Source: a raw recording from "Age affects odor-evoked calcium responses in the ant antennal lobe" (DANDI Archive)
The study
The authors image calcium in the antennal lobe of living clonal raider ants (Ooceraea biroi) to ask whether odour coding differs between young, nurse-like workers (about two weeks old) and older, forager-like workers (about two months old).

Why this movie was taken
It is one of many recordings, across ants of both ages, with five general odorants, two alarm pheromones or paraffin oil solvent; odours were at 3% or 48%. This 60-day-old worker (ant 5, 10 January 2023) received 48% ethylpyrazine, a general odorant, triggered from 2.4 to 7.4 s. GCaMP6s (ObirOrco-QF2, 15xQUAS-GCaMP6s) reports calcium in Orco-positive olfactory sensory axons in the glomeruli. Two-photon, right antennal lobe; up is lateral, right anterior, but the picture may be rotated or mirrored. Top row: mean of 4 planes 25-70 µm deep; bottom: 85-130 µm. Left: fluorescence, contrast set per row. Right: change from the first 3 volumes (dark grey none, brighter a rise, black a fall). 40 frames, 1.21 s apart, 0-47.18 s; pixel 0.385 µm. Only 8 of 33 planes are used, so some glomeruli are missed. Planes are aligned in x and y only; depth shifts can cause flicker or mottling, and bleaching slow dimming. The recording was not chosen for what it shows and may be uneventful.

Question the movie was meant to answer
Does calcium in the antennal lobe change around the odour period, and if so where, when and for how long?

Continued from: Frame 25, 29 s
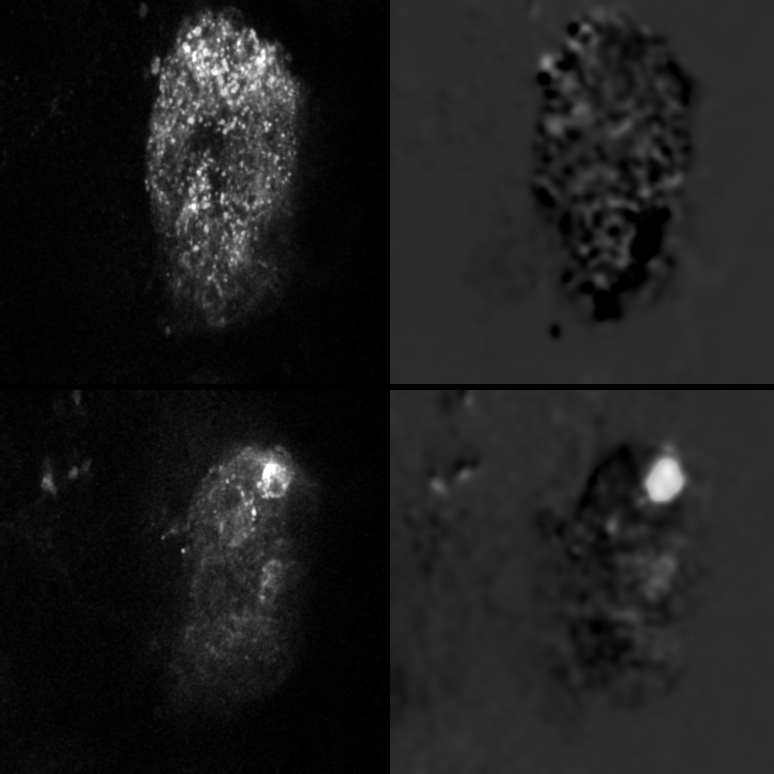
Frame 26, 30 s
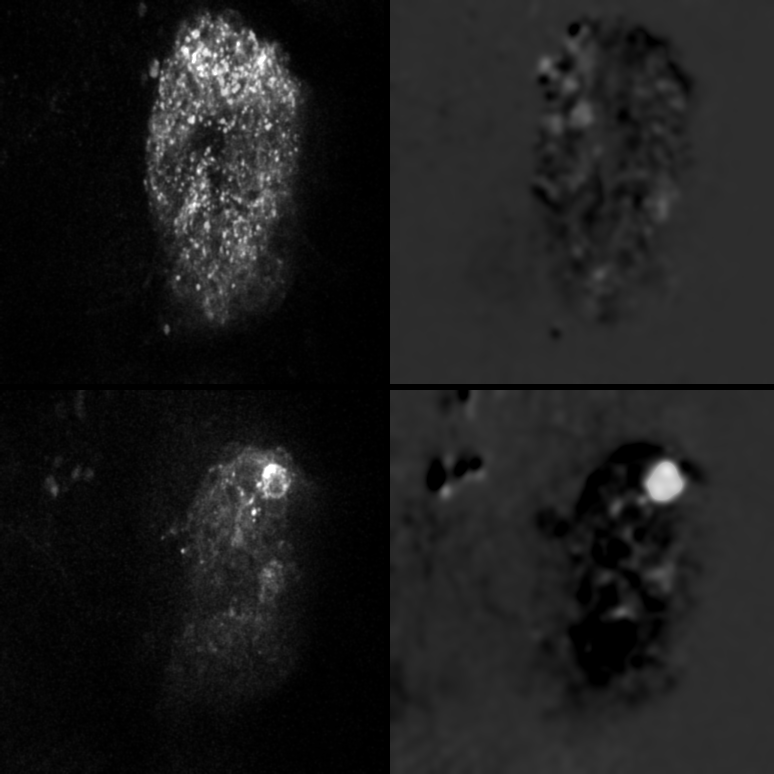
The main glomerulus still holds its calcium load almost 23 s after the odour trigger ended, while the surrounding deep lobe moves again. GCaMP6s darkens within one volume across the medial part and along the lateral and posterior rim, and the outlying bodies turn from mostly bright to mostly dark. This matches the pattern at 25 s. Lateral inhibition could lower calcium in axon terminals, but not in bodies outside the lobe, so displacement remains likelier.

The superficial axons do the opposite: their dark anterior-medial strip clears and the mottling softens. Because the planes are scanned in sequence, a brief movement could catch the deep ones and spare the shallow ones. A small rounded patch shows again on the posterior side, keeping a weak response there possible.

The main glomerulus stays about 130% above baseline as a rounder ring. The second keeps only a smaller, fainter rise amid the darkening, so its real decline, if any, cannot be separated from movement.

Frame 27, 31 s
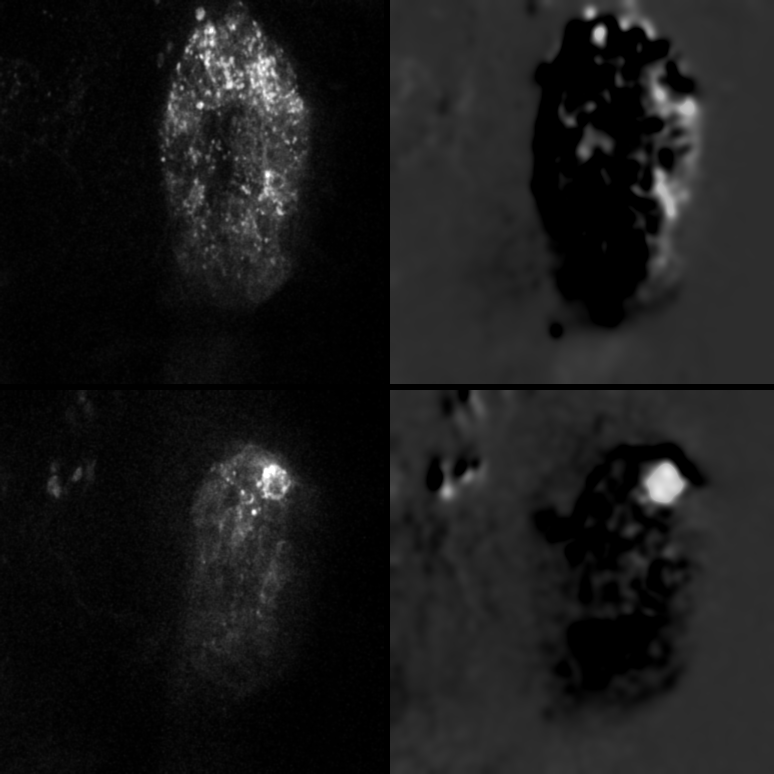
The brain lurches again, much as it did at 27 s, while the main glomerulus still holds its calcium about 24 s after the odour trigger ended. Within one volume the superficial axons darken almost throughout, a bright strip appears along the anterior flank, and the lobe's outline shifts anteriorly around a wider dark core. Faint texture also appears in tissue posterior to the superficial lobe, so these planes may now be cutting deeper tissue. Widespread inhibition could lower axonal calcium, but would not move the lobe's edges. The repeat of the 27 s pattern suggests a recurring body or muscle movement, whose source remains unseen.

In the deep lobe, the main glomerulus keeps its place, its ring of terminals and a signal about 135% above baseline. The second glomerulus is no longer distinct, as its oval gives way to faint streaks. It returned after similar losses at 17 and 27 s, so this is not yet evidence of calcium clearance. The weak posterior superficial response cannot be judged.

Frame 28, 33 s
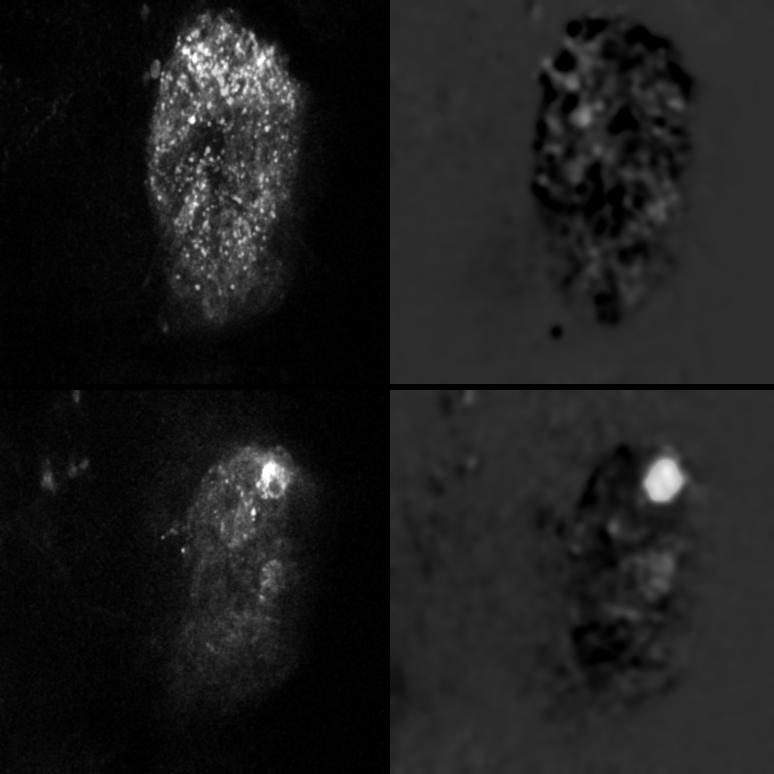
Both responding glomeruli still hold raised calcium about 25 s after the odour trigger ended, and the second one reappears as the brain springs back from its lurch. Its terminals return within one volume as a faint oval in the fluorescence, medial to the main glomerulus, with a matching rise, so its loss at 31 s was again displacement rather than clearance. The main glomerulus stays about 145% above baseline. Its outline narrows and its terminals brighten on the lateral side, probably because it is cut at another level.

The superficial axons regain dense, round puncta as the lobe's outline shifts back posteriorly, and their near-total darkening breaks into mottling. The outlying bodies lose most of their split pattern too. This repeats the recovery at 28 s and supports a recurring, reversible push on the brain over inhibition. A dark medial patch in the deep lobe suggests that the original depth is not fully restored. Small bright spots on the superficial lobe's posterior side remain too close to the mottling to call a response.

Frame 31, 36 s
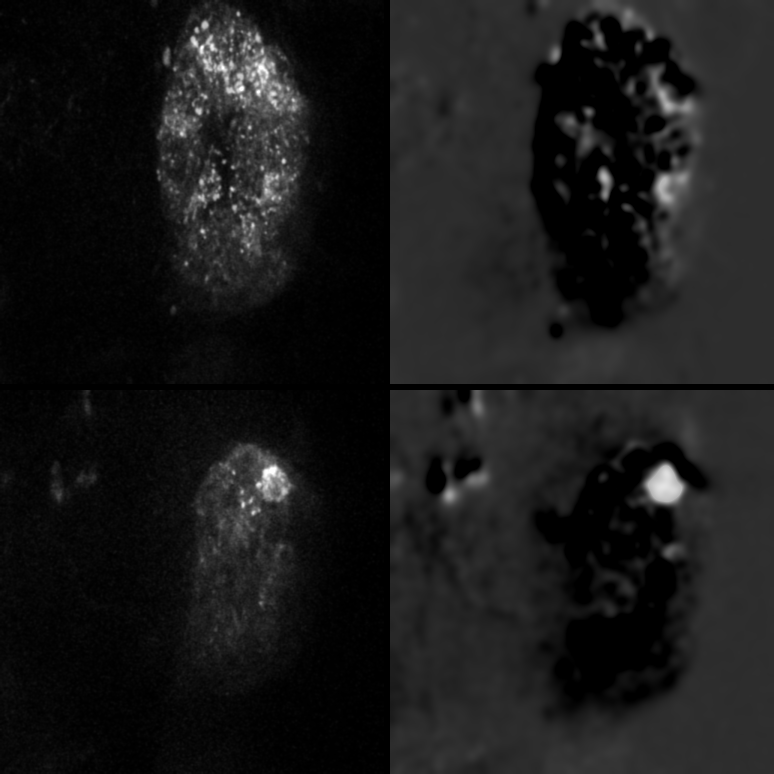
The two responding glomeruli keep raised calcium through a brief calm, before the brain lurches again about 29 s after the odour trigger ended. At 34 and 35 s the superficial mottling softens and the main glomerulus stays about 140% above baseline. The second keeps its oval rise but looks slightly weaker by 35 s. That could be the start of clearance, although the outlying bodies are already darkening, so depth drift is as likely. A few rounded spots return on the superficial posterior side in these calmer volumes, keeping a weak response there possible.

At 36 s most of the axons darken at both levels, the superficial anterior flank brightens and the outlying bodies split into bright and dark halves. The main glomerulus survives as a rounder cluster, while the second is lost in the darkening. This third large lurch, after those at 27 and 31 s, comes about 5 s after the last. Such spacing hints at a rhythmic body movement rather than inhibition, but three events sampled every 1.2 s cannot establish a rhythm.

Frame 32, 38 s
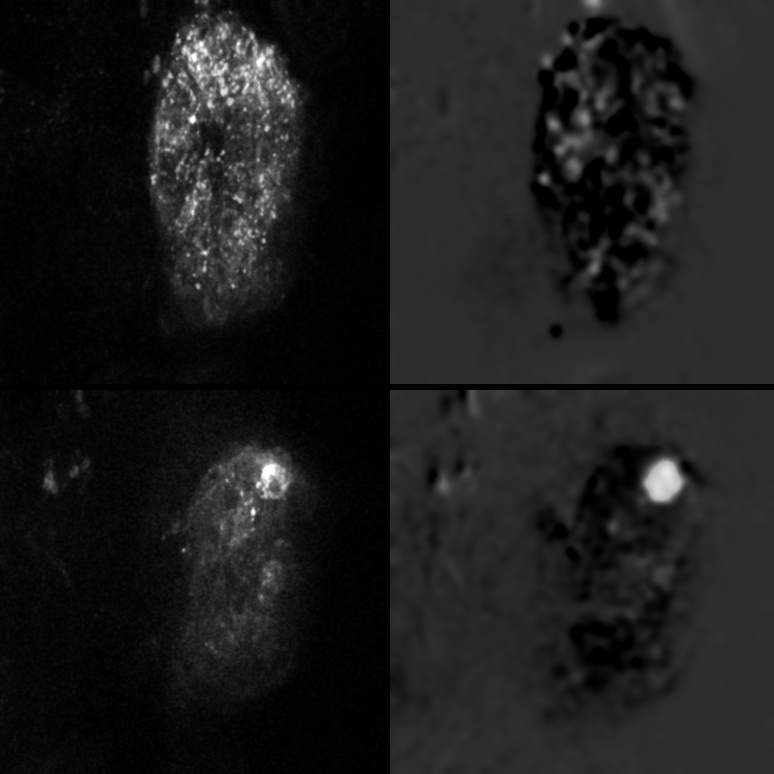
The main glomerulus keeps its calcium load about 30 s after the odour trigger ended, as the brain springs back from its third large lurch. Its terminals again form a bright rim around a darker core, strongest on the lateral side, and its signal returns to about 133% above baseline.

The second glomerulus can be found again as a faint oval of terminals in the fluorescence, so its loss at 36 s was displacement. Its rise above baseline, however, is now diffuse and weaker than after the recovery at 28 s. Calcium may be starting to clear there, but the dark medial patch in the deep lobe shows that the original depth is not fully restored, and bleaching could add to the loss.

The superficial axons repeat the recoveries at 28 and 33 s: the outline shifts back posteriorly, the bright anterior strip disappears and the near-total darkening breaks into mottling. Rounded spots on the posterior side remain only tentative responses.

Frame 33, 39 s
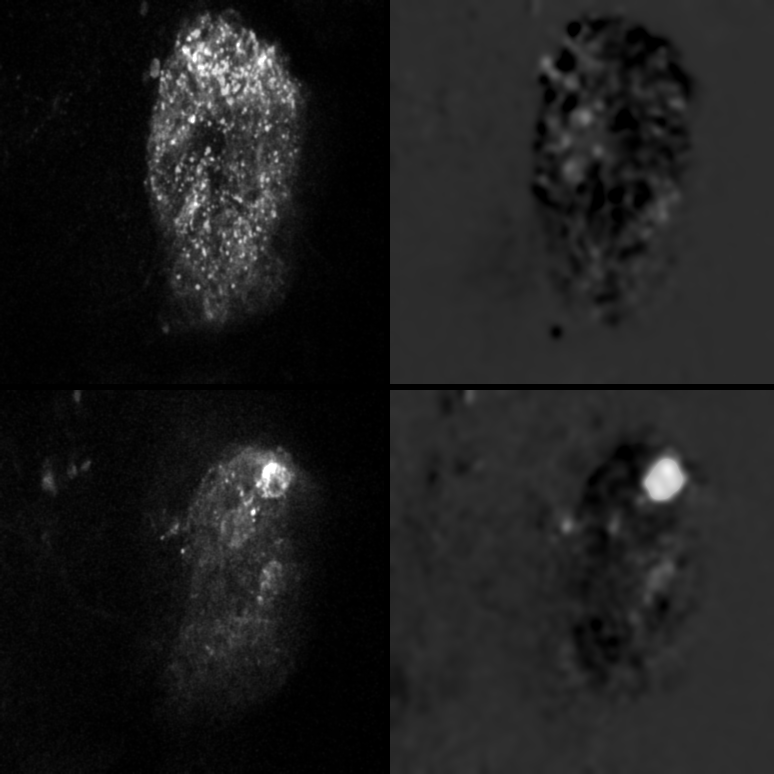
The second glomerulus still holds calcium about 31 s after the odour trigger ended, so its diffuse signal at 38 s was at least partly displacement rather than the clearance I considered. As the brain settles further, its terminals sharpen into an elongated ring in the fluorescence, with a matching narrow rise above baseline. In the same volume the dark medial patch shrinks and the outlying bodies lose most of their split pattern, so a better section through the glomerulus explains the gain more simply than renewed calcium entry. The rise is still modest, so slow clearance or bleaching could be hidden beneath it.

The main glomerulus shows no decline, at nearly 150% above baseline. A small bright spot at the deep lobe's posterior edge replaces a dark one, probably puncta moving into the planes.

The superficial mottling softens markedly, while rounded spots on the posterior side persist. Their recurrence in calm volumes keeps a weak response there possible.

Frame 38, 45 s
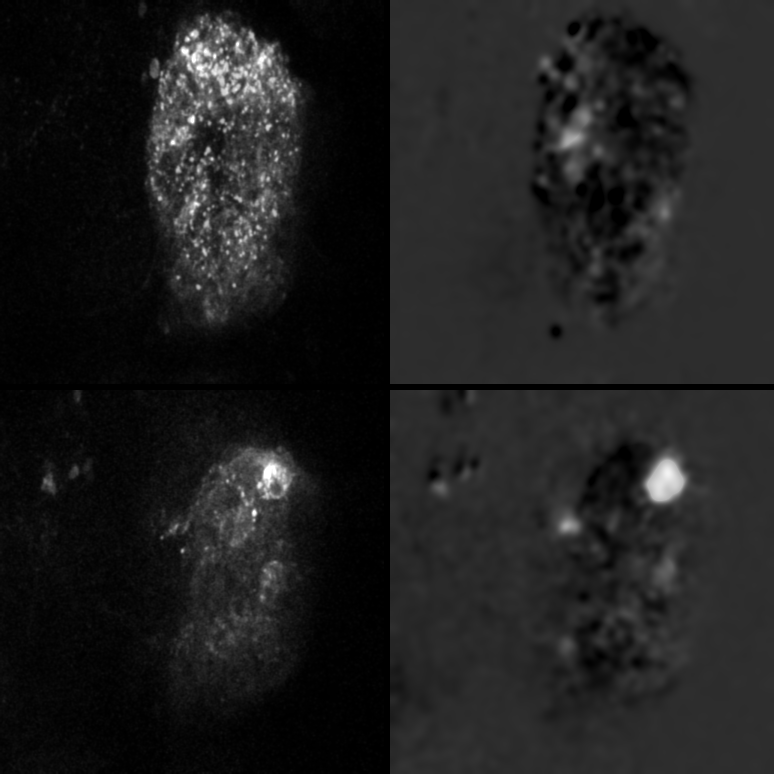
Both responding glomeruli still hold raised calcium about 37 s after the odour trigger ended, through the longest calm since the large lurches began. The main one keeps its ring of terminals and stays 130-145% above baseline, so lingering ethylpyrazine or continued firing remains likelier than GCaMP6s decay alone. The second keeps an oval of terminals and a weak, rather diffuse rise that stays nearly level from 40 to 45 s. It is only about half its strength of 19-25 s, so part of its calcium has probably cleared, although bleaching and small depth shifts may add to the loss.

A new, brighter patch switches on at 44 s on the posterior side of the superficial axons, about 13 µm medial to the brightest of the earlier faint spots, which remain. It is some 7-8 µm wide, and its centre climbs from about 20% above baseline at 42 s to 50-60% at 44 and 45 s. The surrounding puncta keep their pattern as it appears, so movement of the whole lobe does not explain it. Late local calcium entry is possible. A spot directly beneath it, at the deep lobe's posterior edge, also brightens by 45 s. Both could belong to one active structure, or bright axons could be slipping locally through the planes.

No large lurch follows those at 27, 31 and 36 s, which weakens my suggestion of a rhythmic movement.

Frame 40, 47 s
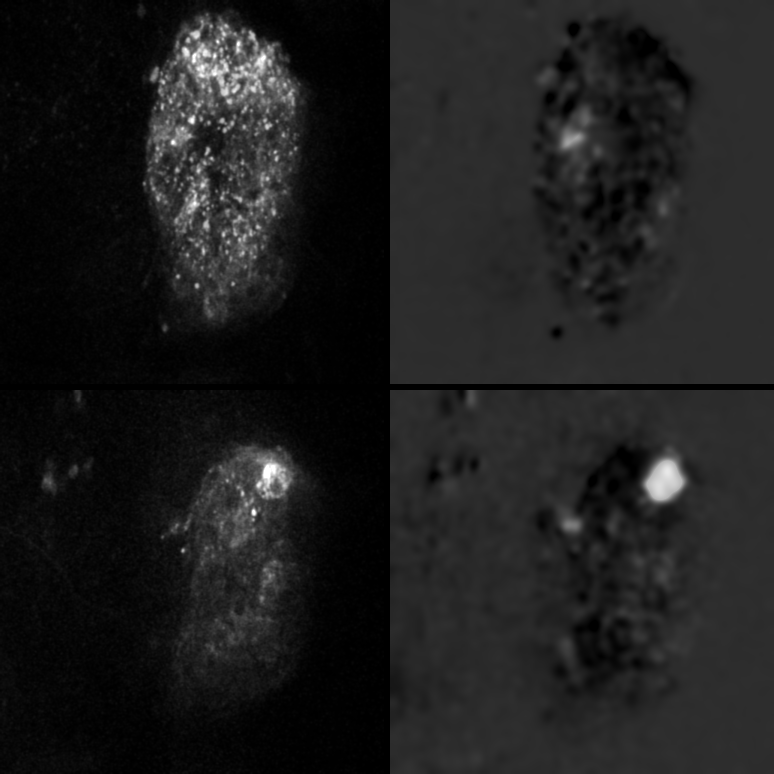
The main glomerulus ends the recording still loaded with calcium, almost 40 s after the odour trigger ended. Its GCaMP6s signal is about 134% above baseline, almost the plateau it reached by 16 s, so these axons probably keep firing, driven by ethylpyrazine lingering on the antenna or by receptor neurons that shut off slowly. Their return to rest lies beyond this movie.

The second glomerulus is probably clearing its calcium. Its rise fades from 45 to 47 s until it barely exceeds the background, although an oval of terminals remains in the fluorescence. The deep lobe darkens mildly around it, so drift or bleaching could contribute.

The bright posterior superficial patch persists. It dips at 46 s and recovers at 47 s together with the spot beneath it at the deep lobe's posterior edge. This shared course fits one structure spanning both levels, but also local drift, so calcium entry there remains unproven.

Overall, ethylpyrazine evoked a sparse, long-lasting response: one strong glomerulus and one weaker one, with most of the imaged lobe showing no clear response.

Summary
Olfactory sensory axons carry odour signals from the antenna into glomeruli, where GCaMP6s reports calcium in their terminals. No glomerulus stood out as active at 0-2 s. After ethylpyrazine was triggered at 2.4 s, one deep lateral-anterior glomerulus became visibly active at 6 s. It rose steeply to 11 s, crept on to about 140% above baseline by 16 s, and held roughly 130-150% in undisturbed volumes until 47 s. A second, weaker glomerulus, farther medially on the anterior side, emerged from about 8 s and was strongest at 19-25 s. It had lost about half its rise by 40 s and barely exceeded the background at 47 s. Both responded again at the matching places in another ethylpyrazine trial on this ant, but not in an ethanol trial. This selectivity fits axons with the same receptor converging on one glomerulus. Continued receptor-neuron firing, perhaps driven by lingering odour, probably sustained the calcium, because indicator decay alone should be much faster.

The brain moved abruptly at 17 s and lurched more strongly at 27, 31 and 36 s. Each time the lobe darkened broadly and then largely recovered, together with changes in bodies outside it, so displacement explains this better than inhibition. Similar displacements occur in this ant's ethanol trial, so they are not specific to ethylpyrazine. The second glomerulus also reappeared after each of these movements.

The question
Yes: calcium rose in one deep glomerulus strongly and in a second weakly, and most of the imaged lobe showed no clear response. The movie answers "where" clearly for these two, within the sampled planes. "When" is answered to within about one volume for the main glomerulus (absent at 5 s, present at 6 s) and less sharply for the second (about 8 s). The same ant's other ethylpyrazine trial also became active at about 6 s, as did a response in one other ant, so much of the 3.6 s lag is probably odour delivery. "How long" is only partly answered: the main response outlasted the recording, almost 40 s after the trigger ended, and the second's fading is mixed with movement and possibly bleaching. The 0, 6, 11, 16, 24, 45 and 47 s frames show this best. Weak posterior superficial signals stay unresolved. One ant cannot test ageing.

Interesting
1. The main glomerulus holds its calcium while the second fades. Their receptors may differ in sensitivity or shut-off as odour lingers. The main persistence is near certain. The difference is likely, since in the other ethylpyrazine trial the second glomerulus also lost about half its rise while the main one kept most of its own. In Drosophila, some odorants, reportedly including certain pyrazines, keep receptor neurons firing for minutes after a brief pulse (PMC4735300). Recording for minutes at several concentrations, with odour at the antenna measured by photoionisation, would separate lingering odour from slow neuronal shut-off.

2. The main glomerulus often shows a bright rim around a darker core, suggesting that sensory axons concentrate in its outer shell, as sensory axon branches do in honeybee glomeruli (PMC4148592). Its rim was already brighter than its core before the odour, and the core brightened as well, so the ring probably reflects axon density more than restricted activity. I am moderately confident, since its shape changes with depth. Full-resolution stacks with synaptic staining and labelled projection neurons would test it.

3. The posterior superficial axons give two kinds of signal. Faint spots, about 25% above baseline, appear from 7 s. The brightest returns at the matching place in the other ethylpyrazine trial, but that place also brightens briefly in the ethanol trial, so it may be unspecific. A separate patch, about 13 µm medial to the brightest spot, switches on at 44 s while the puncta around it stay in place. It could be spontaneous or late activity, but it varies together with a spot directly beneath it, so local drift could mimic it. My confidence is low. Three-dimensional motion correction, repeated trials and paraffin oil controls would decide.

